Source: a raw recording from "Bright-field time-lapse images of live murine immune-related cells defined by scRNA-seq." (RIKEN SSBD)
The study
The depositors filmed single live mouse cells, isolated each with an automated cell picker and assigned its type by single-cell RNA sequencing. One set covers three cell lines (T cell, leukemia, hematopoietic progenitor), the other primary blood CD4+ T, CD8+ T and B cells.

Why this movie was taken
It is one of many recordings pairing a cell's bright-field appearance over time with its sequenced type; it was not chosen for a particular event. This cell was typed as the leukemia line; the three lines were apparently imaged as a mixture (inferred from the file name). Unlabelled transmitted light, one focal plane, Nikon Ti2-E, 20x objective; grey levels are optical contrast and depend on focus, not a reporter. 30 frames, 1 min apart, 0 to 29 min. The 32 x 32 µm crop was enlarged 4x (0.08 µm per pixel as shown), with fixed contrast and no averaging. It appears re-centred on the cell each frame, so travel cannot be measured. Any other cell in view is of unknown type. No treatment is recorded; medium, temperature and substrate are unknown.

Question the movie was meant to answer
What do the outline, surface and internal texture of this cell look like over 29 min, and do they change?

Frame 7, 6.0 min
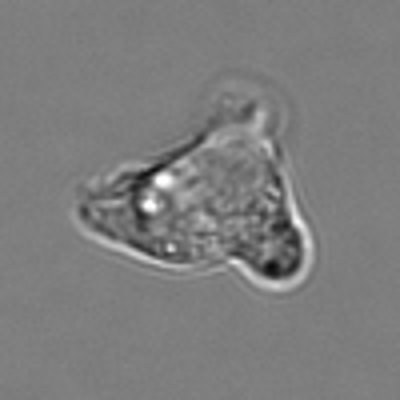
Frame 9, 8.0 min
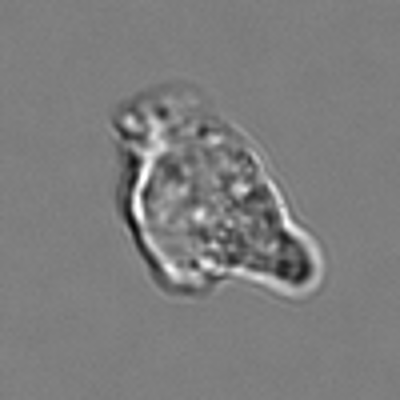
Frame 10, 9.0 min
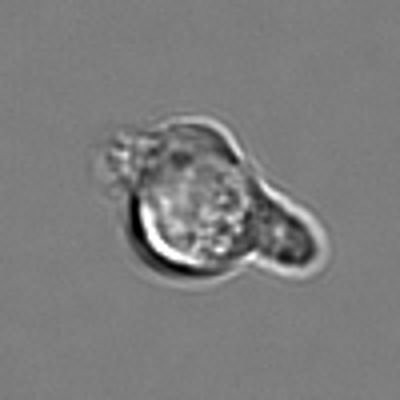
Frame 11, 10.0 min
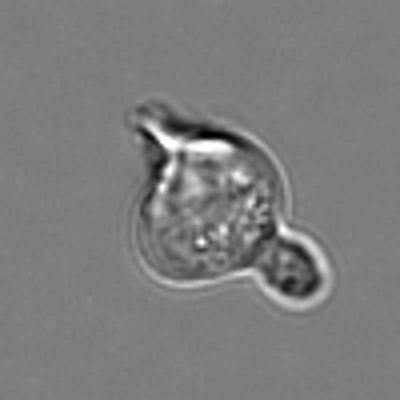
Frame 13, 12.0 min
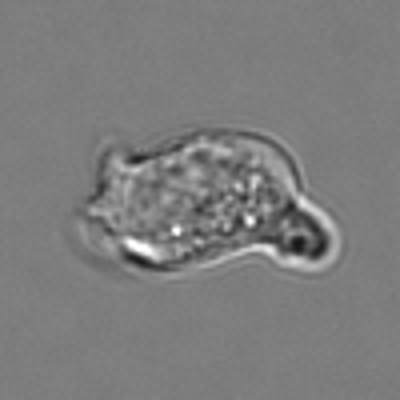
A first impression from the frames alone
A stable rear-like pole outlives many short-lived fronts. Seen: the blunt knob is present in every frame. From about 6-8 min it points in roughly the same field direction, while lobes, veils, folds and spikes elsewhere are rebuilt or removed within 1-2 min, including two-front states at 15-16 min. Established: a uropod normally forms as part of front-rear polarity. Inference: here the rear may be the self-sustaining element, marking where fronts cannot form, rather than following from a stable front. The background gives no reason for a lasting pole, although another cell of this line reportedly keeps a similar knob. Travel is hidden by re-centring, so the rear identity is not shown.

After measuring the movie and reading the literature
Crawling leukaemia cell keeps one lasting tail
By using faint background texture to undo the re-centring of the movie, we find that this one leukaemia cell moved about 90 µm in 29 minutes with its lasting knob usually behind it, while its leading edges kept changing; what holds the knob in place was not tested.

First, what is missing: the causal idea, a self-sustaining rear that decides where fronts may form, needs markers or perturbation and cannot be tested here. The one timing test available does not support it: in 3 of 3 knobbed cells the knob fits past and future travel equally well (p 0.20-1.0).

Seen: in this one cell a blunt, necked knob is present in 30 of 30 frames. From 6 min it stays at the lower right (SD 9.8°), while the direction in which the cell gains ground has SD 42°. Without hand marks, the rear outline stays correlated over 10 min (0.55) and the rest much less (0.26). The first reader's description holds for this cell. It is not general: in plate13_19 the knob is steadier than gained area but fronts also last fairly well, and in plate9_84 the knob turns more than the front (29° v 20°).

The first reader thought travel hidden. Faint background mottle recovers it: 29 of 29 steps confident, 28 of 28 closure checks passed. The cell moved 89 µm net, 10° from opposite the knob; 26 of 29 steps led away from it, or 24 of 29 by the blind outline. A thread trails from the knob tip, clearly at 21-23 min. So the stated refutation, a knob leading or unrelated to travel, is not met. The same holds for plate13_19 (24 of 29) and plate9_84 after it polarises (10 of 10). Net alignment across the three cells gives p = 0.016, but no single cell's mean cosine is unlikely for a random axis (p 0.11-0.23).

Cells without a knob: round leukaemia cell plate11_4, one T-cell-line and one progenitor cell. The progenitor cell nevertheless drifts a median 15.6 µm/min, so movement alone does not prove crawling. Plate13_19 also jumps 26 µm towards its knob in one minute. A round cell on the main movie's plate moved only 2.3 µm in 17 min, which argues against such drift here. Whether the mottle belongs to dish or camera is not settled.

Inferred: a uropod-like rear, about 80%. In plate9_84 a spiky front appears before the knob, one cell against rear-first formation.

Nearest opened paper: PMC2808253, where a stable uropod could dictate the migration axis; PMC8595366 shows a rear refractory to new input. What remains new is another cell line. Re-centring was undone and no averaging or projection was applied, so the excerpting did not produce the knob; out-of-focus fronts may look shorter-lived than they are.

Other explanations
1. Towed tail: knob oriented by past travel and attachment. For: front seen before knob in plate9_84, 1 cell; thread. Against: past travel is not a significantly better fit than future; knob angle hardly follows the previous lateral step in the main movie (r = 0.12; 0.40 in plate13_19, 0.57 in plate9_84 with n = 10). About 40% as the causal reading.
2. Rear as active organiser excluding fronts. For: 0/29 gain directions within 60° of the knob, which any trailing tail would also give; rear outline lasts longer; known in neutrophil-like cells. Against: knob less steady than front in plate9_84; order of appearance there. About 30%; rest undecided.
3. Passive drift of a tethered cell, knob upstream. For: the round progenitor cell moves a median 15.6 µm/min steadily, so passive or stage drift exists in the dataset. Against: step correlations with same-plate cells are -0.06 to 0.23 (simultaneity unknown); spreading towards travel. About 12%.
4. Adherent fragment, dead bleb or second cell. For: smooth dark knob with a dark dot. Against: continuous neck; follows the body for about 90 µm; in plate9_84 the knob forms from the cell's own rear. Under 5%.
5. Imaging or processing artefact. Re-centring and cropping hide travel and were undone; they cannot create a knob. No averaging, no projection, single focal plane; enlargement was bicubic only. No repeated frames. Knob marking bias was checked blind. A single focal plane could hide or exaggerate fronts out of focus, which may inflate front turnover.

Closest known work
Nearest, opened: PMC2808253, microtubules and Rho/ROCK in T cells. Same: a 'stable uropod structure which could dictate the axis of migration', and frequent turning when it is lost. Differs: human CCRF-CEM leukaemic T cells, chemokine, drugs, markers.
Opened: PMC8595366, in neutrophil-like HL60 cells a strong rear is refractory to new receptor input through RhoA/ROCK/myosin II. Differs: optogenetics in 1D channels. It cites Prentice-Mott 2016 on directional memory from long-lived cytoskeletal asymmetries (known here only through that citation; not found by search).
Not opened, abstract only: PMC7010256 (chronic lymphocytic leukaemia cells polarise spontaneously with a uropod); PMC7877599 (directional memory in Dictyostelium).
What is left as new: only that the same arrangement occurs in this mouse leukaemia line with no recorded stimulus, and that travel can be recovered from these re-centred crops.

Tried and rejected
Darkest-patch knob detection failed in about 10 frames, replaced by hand marks and later checked with a blind outline pole. First background registration limited to 20 px gave false matches, replaced by unlimited masked correlation with closure. My earlier statement that the knob fits past travel better than future travel did not survive a paired test and is withdrawn. Thread at 21-26 min is narrowed to clear at 21-23 min. Using the thread to prove the mottle is fixed to the dish failed. Negative correlation of knob angle with the next lateral step (r = -0.46, main) was not repeated (-0.05, 0.29). A saturated high-gain view was uninformative; a pooled mosaic showed no continuous deposited trail. The 21-23 min displacement in plate13_19 passed closure, so it was kept as unexplained.

